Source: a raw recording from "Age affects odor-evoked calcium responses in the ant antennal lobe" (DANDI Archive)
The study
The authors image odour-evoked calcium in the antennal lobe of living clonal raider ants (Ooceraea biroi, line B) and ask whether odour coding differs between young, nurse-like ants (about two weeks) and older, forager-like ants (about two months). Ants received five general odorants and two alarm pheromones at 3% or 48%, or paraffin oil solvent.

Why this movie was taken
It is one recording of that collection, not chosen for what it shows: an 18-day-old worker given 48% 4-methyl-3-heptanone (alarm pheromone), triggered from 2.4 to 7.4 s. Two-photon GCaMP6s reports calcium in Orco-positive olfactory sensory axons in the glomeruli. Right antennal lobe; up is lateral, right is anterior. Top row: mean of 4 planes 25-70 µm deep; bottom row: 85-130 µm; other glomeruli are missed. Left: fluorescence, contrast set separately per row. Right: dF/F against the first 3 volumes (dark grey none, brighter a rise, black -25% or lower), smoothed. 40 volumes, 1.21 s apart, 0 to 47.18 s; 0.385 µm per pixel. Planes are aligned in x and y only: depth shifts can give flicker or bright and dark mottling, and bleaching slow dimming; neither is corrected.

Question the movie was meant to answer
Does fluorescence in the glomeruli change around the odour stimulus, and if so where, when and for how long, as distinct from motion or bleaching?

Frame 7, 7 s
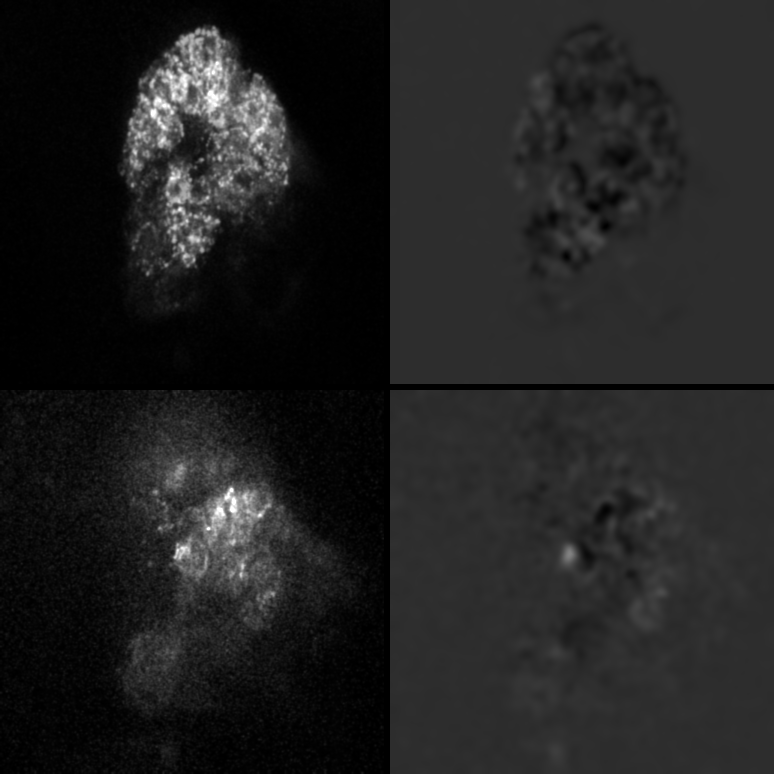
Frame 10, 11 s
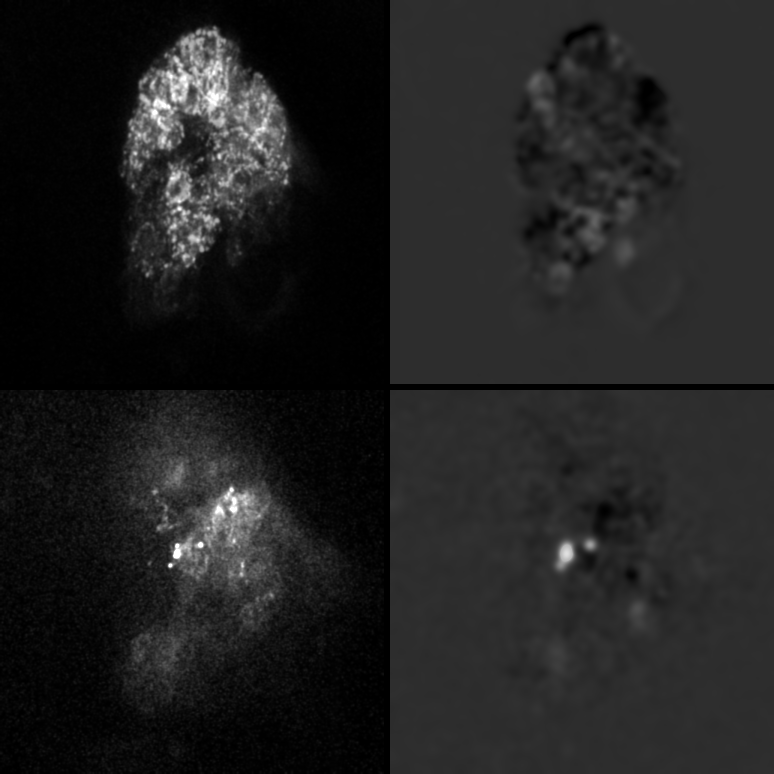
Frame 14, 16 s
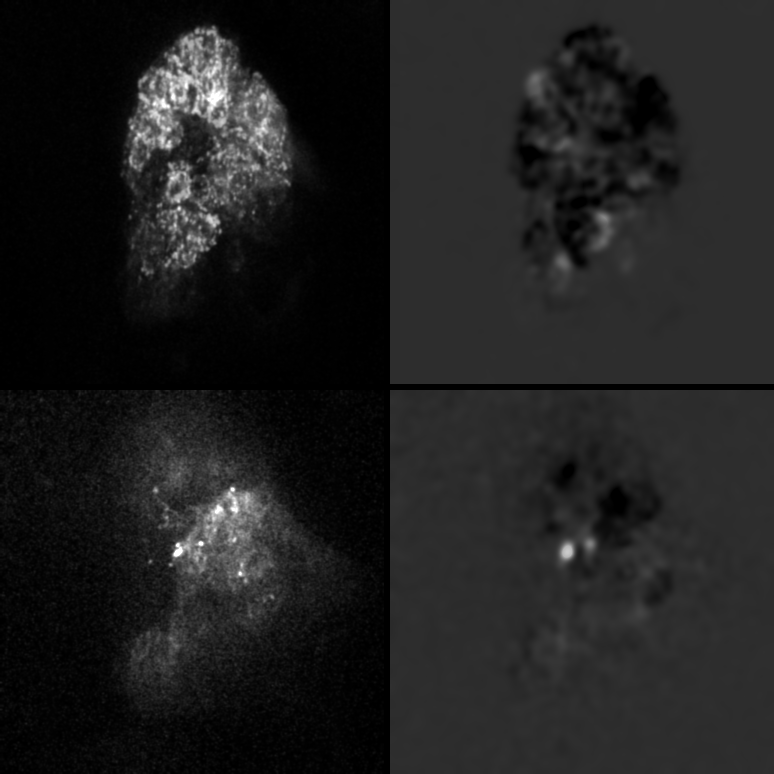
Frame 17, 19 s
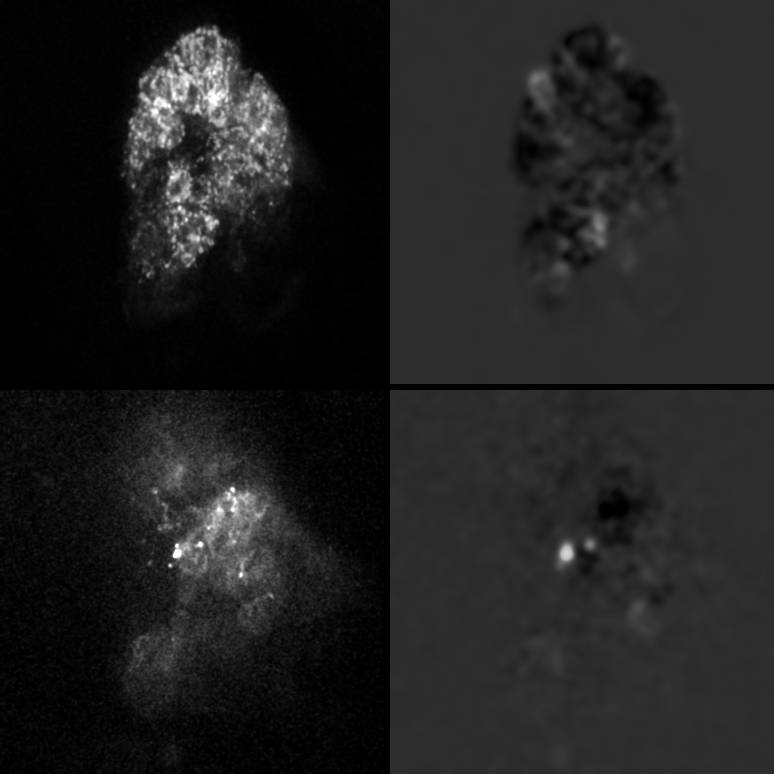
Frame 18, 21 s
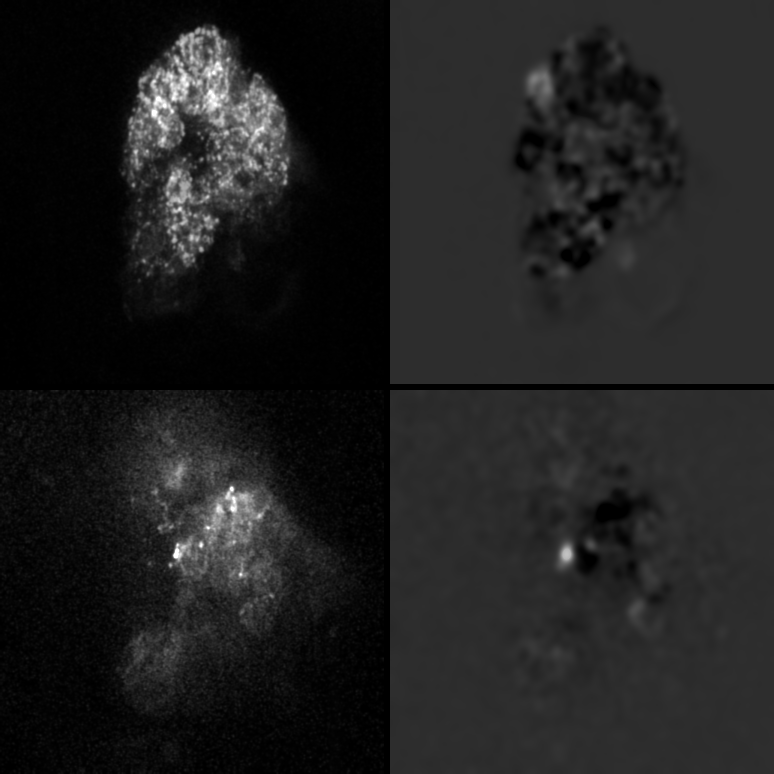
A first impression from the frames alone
A strong response confined to a few varicosity-like puncta that lasts about half a minute after a 5 s trigger. Seen: the posterior puncta brighten at 7 s, become the strongest dF/F feature from 8 to about 19 s, then shrink and fade until about 41-45 s. The rise sits in compact puncta rather than filling a rounded glomerulus. Established: olfactory axons sharing a receptor usually spread through one glomerulus, and GCaMP6s in most neurons clears in seconds. Inference: this could be the edge of a glomerulus mostly outside the sampled planes, a few strongly loaded axons or their incoming bundle. The long tail could come from lingering pheromone, continued firing or slow calcium clearance.

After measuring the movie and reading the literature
Alarm odour lights up few spots half a minute
In one young ant's smell centre, a few tiny spots on incoming nerve fibres brightened near the end of a five-second puff of alarm odour and took over half a minute to fade; the same site brightened in that ant's second trial but not clearly in two other ants, such slow fading is ordinary in these recordings, and the spots may belong to a smell-processing ball only partly imaged.

What could not be tested comes first. Only averages of planes were available (8 of 33), with no calcium-insensitive channel and no odour sensor, so neither the anatomy of the spots nor the cause of their slow fade was tested. The finding rests on one ant: the main trial and one repeat by position, and not on two other ants given the same odour (one too mottled to judge).

Sensory axons sharing a receptor normally converge on one glomerulus, so a response confined to spots would be odd if the whole structure were in view. The observation holds. Spots at the posterior edge rise 340-374 units while the next peak nearby is 31. Pooled dF/F is flat through 6.0 s, 0.42 at 7.3 s, peaks at 1.64 at 12.1 s, halves at 26.6 s and reaches baseline by about 45 s. Up to 49% of pixels clip; an unclipped rim halves at 20.6 s. The adjacent ring-like glomerulus does not rise.

Motion is the main rival. In-plane shifts are 0.2 px or less, and post-odour volumes whose surroundings match pre-odour ones still read more than twice as bright. Against this, a slow drift component correlates -0.82 with the spots, and the same ant's solvent trial has sustained punctate rises elsewhere, 6 of 9 passing the same surround test. Their surroundings had mostly changed more than in the main movie. The site's window is quiet in solvent, though one solvent rise lies about 6 µm from a mapped satellite. In the second pheromone trial three spots map within about 2.3 µm, but matching was post hoc, a fixed structure would reappear even under motion, and kinetics differ: a pre-odour ramp, a 24 s peak and r=0.61 with a depth-like component.

The interpretation is partly supported. The tail is not special: filled glomeruli in two other ants and the dorsal glomerulus in this movie fade over tens of seconds. The paper integrates frames 6-40 and notes slow decline in one glomerulus. Fly work reports sustained sensory-terminal calcium and a delayed store-dependent component after 5 s odours.

Plane averaging and omission could make an ordinary glomerulus look like spots; that is my preferred but inferred explanation. A sub-glomerular response remains possible; differences within glomeruli are known in Xenopus, the source's minimum filter would tend to hide it, and the raw planes would decide. What is left as new is small: compact posterior spots in one ant.

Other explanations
1. Depth shift or slow drift moving bright puncta into plane (about 12%). For: 6 of 9 solvent rises pass the surround test; PC2 r=-0.82; a fixed structure would reappear at the same place even if motion caused the rise, so the repeat does not exclude this. Against: best pre-post match in the main movie (0.964) nearly equals pre-pre (0.971), whereas for solvent blobs it was usually lower (0.84-0.92 against 0.93-0.98; one exception at 0.962 against 0.980); matched frames.
2. Air-flow, mechanical or carry-over odour response (about 6%). For: timed rises in solvent at other positions. Against: quiet at this site.
3. True sub-glomerular response or incoming bundle (about 20% of the evoked share). For: compact in both trials although baseline pictures differ. Against: planes missing; hull fill is no evidence, since a filled glomerulus scored 0.38 against 0.35.
4. Tail: lingering pheromone, continued firing, or slow calcium/GCaMP6s clearance. Not separable here.
5. Processing: averaging four planes 15 µm apart and omitting 25 of 33 could produce the compact look; display clipping flattens the peak; x-y-only alignment leaves depth motion. None of the averaging or clipping creates the timing.

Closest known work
NEAREST: PMC11265976 (opened; source). Same: sparse 4M3H responses with time courses followed to the trial's end. Differs: glomerulus-sized ROIs, no puncta. Left as new: only the compact posterior spots in one ant.
PMC8270923 (opened in passages; Xenopus larvae). Same: axon terminals within one glomerulus separable by activity. Differs: amphibian, amino acids, weak stimuli.
PMC6581506 (opened in passages; Drosophila). Same: calcium in sensory-axon terminals is sustained, unlike firing; decay outlasting the stimulus noted for some glomeruli in the PN analysis. Differs: whole glomeruli.
PMC3226658 (opened in passages; Drosophila). Same: a 5 s odour adds a delayed store-dependent component in sensory terminals. Differs: bioluminescent probe, whole lobe.
PMC5960692 (opened in passages; Drosophila). Same: post-odour responses in sensory axons with near-rectangular pulses. Differs: post-odour pattern unlike the odour pattern.
PMC13733831 (opened; abstract only; O. biroi pupae): spontaneous activity.
PMC2841603 (not opened; Camponotus imaging; search only). The predecessor Hart et al. paper was not found in the searches.

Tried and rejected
Residual xy motion as cause (0.2 px or less). Fast depth flicker as cause (PC0 r=-0.30; matched frames); slow drift (PC2 r=-0.82) not fully excluded. Surround-prediction z as a stand-alone test: rejected, because 6 of 9 solvent blobs also exceeded 4. Spot-specific slow clearance: rejected, because filled glomeruli decay as slowly. Exact decay constants: not trusted (baseline fits at bound, clipped pixels). Hull fill as evidence of sub-glomerular structure: rejected. The repeat as proof against motion: rejected, since a fixed structure reappears either way.

